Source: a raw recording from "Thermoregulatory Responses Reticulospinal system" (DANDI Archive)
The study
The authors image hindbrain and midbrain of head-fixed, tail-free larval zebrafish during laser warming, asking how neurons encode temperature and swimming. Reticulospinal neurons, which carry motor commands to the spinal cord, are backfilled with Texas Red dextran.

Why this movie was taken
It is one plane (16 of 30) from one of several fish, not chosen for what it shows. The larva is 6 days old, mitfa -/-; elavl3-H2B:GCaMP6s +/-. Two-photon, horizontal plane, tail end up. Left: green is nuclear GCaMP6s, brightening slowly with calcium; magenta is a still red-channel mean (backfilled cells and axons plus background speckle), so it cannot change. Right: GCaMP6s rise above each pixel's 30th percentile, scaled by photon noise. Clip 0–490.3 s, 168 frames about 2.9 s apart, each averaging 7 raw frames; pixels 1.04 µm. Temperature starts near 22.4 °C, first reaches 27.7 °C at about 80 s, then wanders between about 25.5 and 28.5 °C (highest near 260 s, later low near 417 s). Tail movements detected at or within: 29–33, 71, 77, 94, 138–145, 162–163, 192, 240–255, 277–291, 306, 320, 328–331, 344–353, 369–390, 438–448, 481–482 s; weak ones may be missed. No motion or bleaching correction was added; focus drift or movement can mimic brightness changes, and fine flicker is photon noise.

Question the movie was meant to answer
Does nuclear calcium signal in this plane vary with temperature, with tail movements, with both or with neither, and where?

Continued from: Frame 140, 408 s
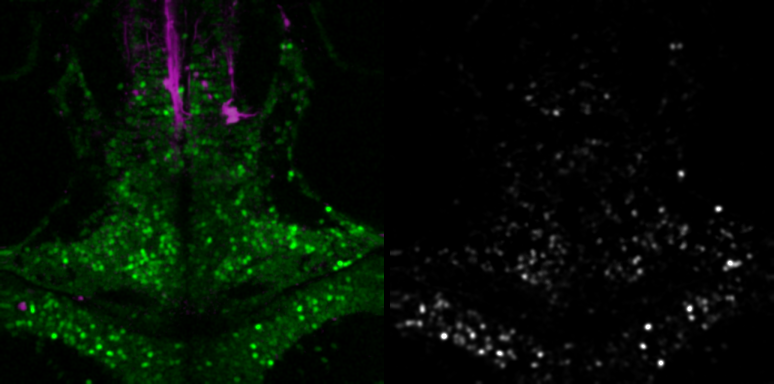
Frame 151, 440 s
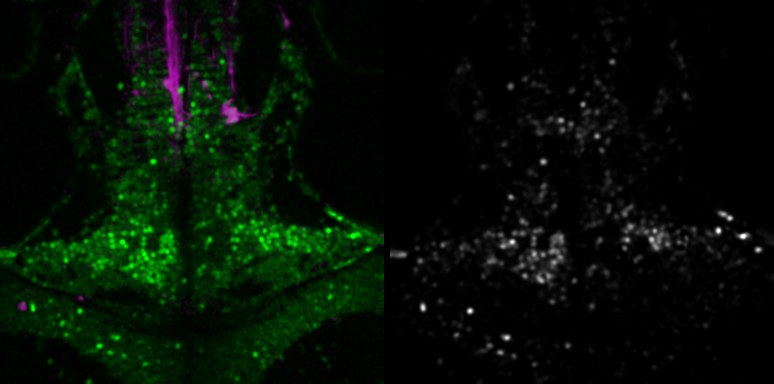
Midbrain neurons stay active on both sides through the temperature low near 417 s, then quieten in place as the fish rewarms. Opposite the large backfilled cell, activity holds to about 428 s and then declines gradually, still partly raised at 440 s when swimming has resumed; the backfilled side is quiet by about 437 s. Most nuclei active at 402 s are active again at 423 s and rostral hindbrain texture barely changes as they fade, so calcium decay now looks likelier than I allowed at 408 s. The cells could be cool-active, but similar midbrain clusters fell quiet within seconds while the fish was cooler at the start, and none fired for so long near 26 °C at 200-230 s, arguing against simple cold coding. On the backfilled side, an added medial burst at 423 s is gone by 429 s, resembling earlier spontaneous assemblies.

Opposite the backfilled cell, near-midline rostral hindbrain nuclei strengthen from 423 to 435 s, holding position. Preceding detected movement, this fits premotor build-up, rewarming or spontaneous activity. At 440 s, within the 438-448 s movements, caudal groups and both rostral clusters brighten, consistent with motor drive, arousal or feedback; a flare at the lateral tip suggests that some displacement again contributes.

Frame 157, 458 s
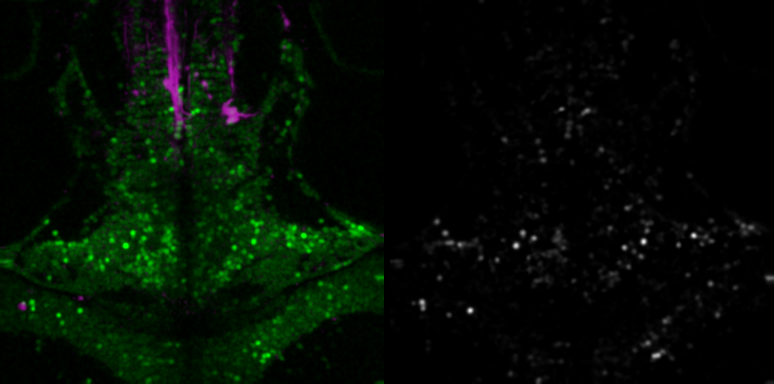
The hindbrain follows the separate bouts within the 438-448 s swimming period, then decays within a few seconds. Both rostral clusters brighten at 440 s, after the 438-439 s movements, dip at 443 s and rise again at 446 and 449 s, after movements at 445 and 448 s, keeping their arrangement. The caudal groups, the lateral strips and the large nucleus at the lateral edge of the caudal hindbrain also surge at 449 s. The caudal hindbrain then loses about 40% of its rise by 452 s, well within the pace of nuclear calcium decay [PMC8154985], so motor drive, arousal or sensory feedback is a sufficient explanation, with displacement a minor contributor. Opposite the large backfilled cell, two near-midline nuclei are bright at 449 s and dim in place, step by step, to 458 s. A compact rostral nucleus on the backfilled side peaks at 449-452 s and is still bright at 458 s.

Midbrain neurons on the backfilled side light up at 452 s and weaken by 455 s. This could be another one-sided assembly, but its timing, just as the caudal groups fade, leaves a plane shift plausible.

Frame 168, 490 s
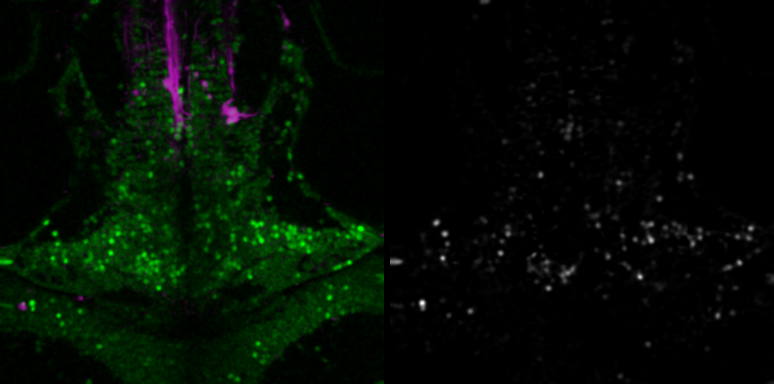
The hindbrain makes one last movement-linked response, but a midline group shows that swimming is not its only driver. The row just headward of the large backfilled cell's level rises at 464 s, stays strong and in place to 479 s with no detected movement, then weakens by 490 s. It followed swimming closely at 284-308 s, so it may also respond to rewarming, arousal or premotor build-up. The compact pair level with the backfilled cell, bright again near 458 s as the fish reached about 27.7 °C, instead fades by 476 s as it cools below 27 °C.

At 473-476 s midbrain neurons opposite the backfilled cell fire together, fade by 479 s and are quiet by 484 s, while the hindbrain barely changes at first, supporting a spontaneous assembly.

A nucleus at the backfilled cell's headward edge is bright at 479 s, brighter at 484 s after the 481-482 s movement, and dim by 490 s. It could be that cell's own or a neighbour's. The caudal rise at 484 s loses over 80% in one frame, faster than nuclear calcium should fall, so it probably includes displacement.

Overall, hindbrain signal follows movement most often, with displacement inflating some peaks, and a small midline pair follows warmth in every warm period.

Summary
In larval zebrafish, heat signals reach the hindbrain, where circuits can shape swimming, and reticulospinal axons carry the commands to the spinal cord. Nuclear GCaMP6s shows the slower part of this activity. The hindbrain worked mostly in episodes. Nuclei on both sides brightened after most movement groups, about 15 of 19, including those near 29-35, 138-145, 162, 192, 240-242, 253-255, 306, 328-331, 438-449 and 481 s, then quietened within seconds. The falls of 50-60% per frame in many episodes are what nuclear calcium should show [PMC8154985]. Faster falls near 38 and 487 s, and a 1.4 µm jump of the brain at 35 s, show that displacement inflated some peaks. Responses at 194 and 308 s are among the cleanest, because the nuclei kept their arrangement. Two other larvae also brightened around their movements.

The midbrain followed a different schedule. Its initial activity faded within about 10 s, and later groups fired briefly, often on one side (112, 170, 182, 217, 370 and 476 s). Both sides stayed active from about 395 to 430 s, as the fish cooled.

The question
Both, in the hindbrain; neither consistently in the midbrain. Many caudal and rostral hindbrain nuclei vary with tail movement, on both sides, though motor drive, arousal and feedback cannot be separated and movements at 94, 286, 320 and 369 s brought little response. A smaller group varies with temperature. A compact near-midline pair level with the large backfilled cell rose in the main warm periods (64-97, 140-165, 240-290, 349-390 and 440-465 s) and was quiet near 112, 200-235, 311-326 and 416-435 s. It followed temperature even well away from detected movements and began rising at 61-64 s, before the 71 s movement. A few rostral nuclei behaved similarly but also jumped with movement when the fish was cooler. Caution is needed: swimming was commoner when warm, and the brain slid along its axis with temperature. Drift is an unlikely full explanation for the pair, because the tissue pattern at 70-97 s matched later cool periods better than later warm ones. Midbrain activity occurred when the fish was cool (0 s), warm (112 s) and near its low (417 s). This is one plane in one fish.

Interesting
1. The midline pair beside the backfilled cell could carry warmth toward swimming circuits, or a swim readiness that warmth raises. Confidence is moderate that it is calcium, lower that heat rather than swimming drives it. Motion-corrected volumes with warm and cool steps in a paralysed fish would separate these.

2. Midbrain neurons fire in local, one-sided groups, clearest at 170-191 and 473-484 s. The groups near 182 and 370 s share about half or more of their nuclei, so assemblies recur. I am moderately confident that these are calcium events, less so that they are spontaneous. Recording at constant temperature in darkness would test this.

3. A lateral midbrain nucleus opposite the backfilled cell, dark until 167 s, turned on at 170-176 s and stayed on for most of the remaining five minutes, weakening after about 460 s. It may be tonically active, or an unhealthy cell with lasting high calcium. Confidence is low because slow drift could bring it into focus. Depth stacks before and after, electrical recording and a cell-death stain would distinguish these.

